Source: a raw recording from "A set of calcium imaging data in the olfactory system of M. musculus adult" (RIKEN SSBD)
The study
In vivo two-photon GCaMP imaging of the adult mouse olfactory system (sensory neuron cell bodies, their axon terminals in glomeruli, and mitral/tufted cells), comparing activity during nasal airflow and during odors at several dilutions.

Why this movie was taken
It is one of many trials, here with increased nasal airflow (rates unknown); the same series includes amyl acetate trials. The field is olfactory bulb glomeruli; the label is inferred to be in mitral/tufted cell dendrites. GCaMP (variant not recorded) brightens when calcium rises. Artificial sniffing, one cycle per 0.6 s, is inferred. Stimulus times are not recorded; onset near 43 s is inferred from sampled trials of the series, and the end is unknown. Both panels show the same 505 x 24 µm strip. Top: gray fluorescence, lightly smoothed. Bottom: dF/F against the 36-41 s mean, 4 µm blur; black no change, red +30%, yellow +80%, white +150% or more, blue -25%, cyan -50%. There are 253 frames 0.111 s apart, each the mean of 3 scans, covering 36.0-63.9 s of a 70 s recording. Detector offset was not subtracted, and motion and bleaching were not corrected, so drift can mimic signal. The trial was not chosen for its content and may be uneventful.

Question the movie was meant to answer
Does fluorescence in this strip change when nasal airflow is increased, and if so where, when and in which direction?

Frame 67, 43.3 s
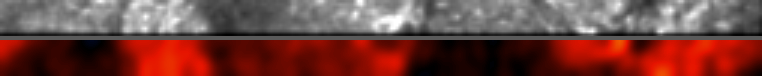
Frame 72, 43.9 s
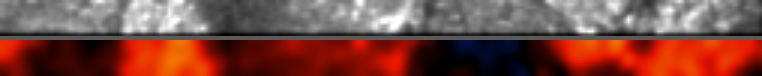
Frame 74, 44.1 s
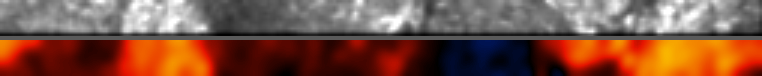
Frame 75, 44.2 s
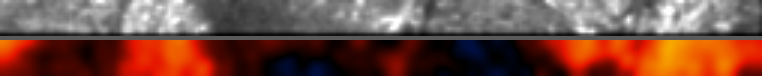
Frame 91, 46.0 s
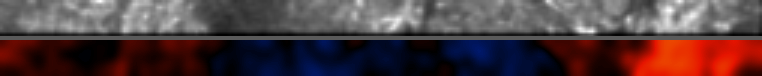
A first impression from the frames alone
Opposite-sign glomeruli: responders step into a lasting deficit at about 55.5 s while the patch beyond the gap overshoots, although its earlier dip had nearly gone. Frames: the outer zone rises at 43.3 s and decays. Within about 0.5 s around 55.5 s it then drops to roughly 10% below reference and stays low, still rhythmic, until the end. The patch beyond the gap does the reverse: 2-6% low during the response, only about 1% low by 54.9 s, then climbing to about 8% above by 57 s. The low territory at 44.7-47.1 s and the raised territory at 57.5-60.7 s share an oblique edge. The raised area also has a thin tail under the inner far-end zone, near the part that failed to brighten at 44.2 s, so the opposing unit may be one anatomical glomerulus. Because the measurable dip had almost recovered before the step, simple release of a visible suppression does not account for the overshoot. Inference: inhibition and a compensating drive may have come to balance during the stimulus, with the compensation exposed at offset; or airflow itself has opposite effects on the two receptor inputs. Known: reduced glutamate input often accompanies dendritic calcium suppression (PMC8059884, cited in the notes).

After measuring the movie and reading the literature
Suppressed smell unit overshoots when stimulus ends
In two of two trials in one mouse, one with stronger airflow and one with an odor, the same patch of olfactory bulb dimmed while most neighbours responded, partly recovered during the stimulus, and became brighter than at the start when the response ended.

What causes the effect cannot be tested here: no flow or valve record, varied duration, input imaging or blocker exists, and only two trials of one field in one animal could be opened.

Seen in the airflow trial: most of the strip brightens, but one patch beyond a dark gap dims by 5.6%, is 1% below reference just before the response ends near 55.5 s, and then stands 12% above it. The outer zone falls from +10% to about -16% at nearly the same time. All 10 subregions of the patch dip and then exceed +4%, and none of 62 outside do. Motion is far too small, and averaging or smoothing cannot make opposite steps that last many sniff cycles; the unsubtracted detector offset changes their size but not their sign.

The amyl acetate trial narrows the finding. There the patch again dims by 4.9% and overshoots by 9.4% (8 of 10 subregions, 0 of 62 outside). So the behaviour is not specific to airflow, unless the odor valve also alters flow. The outer zone is not the patch's counterpart: it was still well above baseline when the patch jumped, and turned negative only after about 57.5 s. The patch's jump coincided with the fall of territories to its left. Under airflow the adjacent left territory rose only briefly and then lay slightly below reference, so no single neighbour explains both trials.

The first reader's key step, that the dip had almost gone, holds only in part. Recovery is 82% or 54% under airflow, depending on whether 36-41 s or 41-43 s is the reference, and 50% or 65% in odor. A simple return to baseline is excluded; suppression followed by rebound is not, and is my best account at about 50%. The main rival, at about 25%, is that flow after the stimulus was lower than before.

Several measurements went against my reading. The rhythm survives the dip, so a calcium floor is not supported. The patch moved with the outer zone before onset, r = +0.87, and after offset opposed the left territory clearly only in the odor trial. In the airflow trial its step lags the responders' by about half a second.

The nearest paper I opened, PMC4219419, reports occasional mitral off-responses after 15 s odors. Suppressed glomeruli among excited ones, suppression inherited from reduced glutamate, and flow-dependent mitral patterns are also in print. What remains new is this sequence in one glomerular territory under airflow alone, seen once, with the probable source paper unread. It is a clear example of a known kind.

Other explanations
1. Flow after the step is lower than before the stimulus, and the patch is favoured by low flow (about 25%). For: several responders go below reference together; outer-zone rhythm falls from 9.3 to 6.0%; the odor valve could also change flow. Against: x 290-400 keeps its rhythm (8.9 to 9.6%) and left territories recover near 60 s at different rates. Needs a flow record; none exists.

2. Compensation built up against continuing inhibition and exposed at offset, as the first reader proposed (about 12%). For: partial recovery during the stimulus in 2 of 2 trials, and no clear floor. Against: recovery is only 54-82% (airflow) and 50-65% (odor), depending on reference; no second signal shows that inhibition continued.

3. Release of inhibition below its resting level because neighbours undershoot (about 10% as sole cause). For: in odor the step coincides with left territories falling to -16 to -20%. Against: under airflow x 290-400 stays near baseline while the patch is +12%.

4. Motion, focus, bleaching, spill-over or averaging (under 3%): checks. Spill-over would make the patch follow its neighbours.

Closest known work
Nearest opened: PMC4219419, anesthetized mouse, GCaMP, 15 s odors; mitral cells occasionally give off-responses, and none was found in nearly 1000 tufted cell-odor pairs. Same: off-responses after long stimuli. Differs: cell bodies, odor not airflow. What is left as new: dip, partial recovery and overshoot of one glomerular territory under airflow alone, in one trial, with the source paper unread.

PMC11908152 (opened): awake mitral/tufted glomeruli; excitation and suppression correlate across a field, modelled by interglomerular inhibition; it cites other work in which excitation poorly predicted the amount of suppression, as here. No overshoot in the passages read.

PMC8059884 (opened): calcium suppression nearly always accompanies reduced glutamate. No airflow steps or overshoot in the passages read.

PMC3027679 (opened): nasal flow rate changes rat mitral/tufted patterns, including suppressive synchronized units. Unit recordings; no offset rebound in the passages read.

PMC3610170 (opened): awake offset responses can come from sniff bursts; the 0.60 s rhythm here is constant.

PMC7335155 (not opened, abstract): antagonism in sensory neurons, a lead for input-level suppression. PMC4633092 (could not be opened).

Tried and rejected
Phase_cross_correlation with a keyword this version lacks failed; replaced by integer-pixel correlation. Motion, duplicate frames and saturation as causes: rejected. The outer zone as the patch's partner: rejected by the odor trial. A pixel-for-pixel mirror of dip and overshoot: not found (r about 0 in both trials), though overshoot maps agree between trials (r = 0.84 over x 420-640). The tail under the inner zone: weak. A fixed antagonism: before the stimulus in the airflow trial the patch varied with the outer zone (r = +0.87). A sniff-rate change at offset: rejected. My own first claim that equal dips reflect a calcium floor: not supported, the rhythm persists during the dip. My first claim that the odor-trial dip had nearly recovered: withdrawn, since that average included a cycle touching the step; half the dip remained. Step fits for x 290-400 in the airflow trial are unreliable, because its baseline also gives a 13.8-point 'step'.

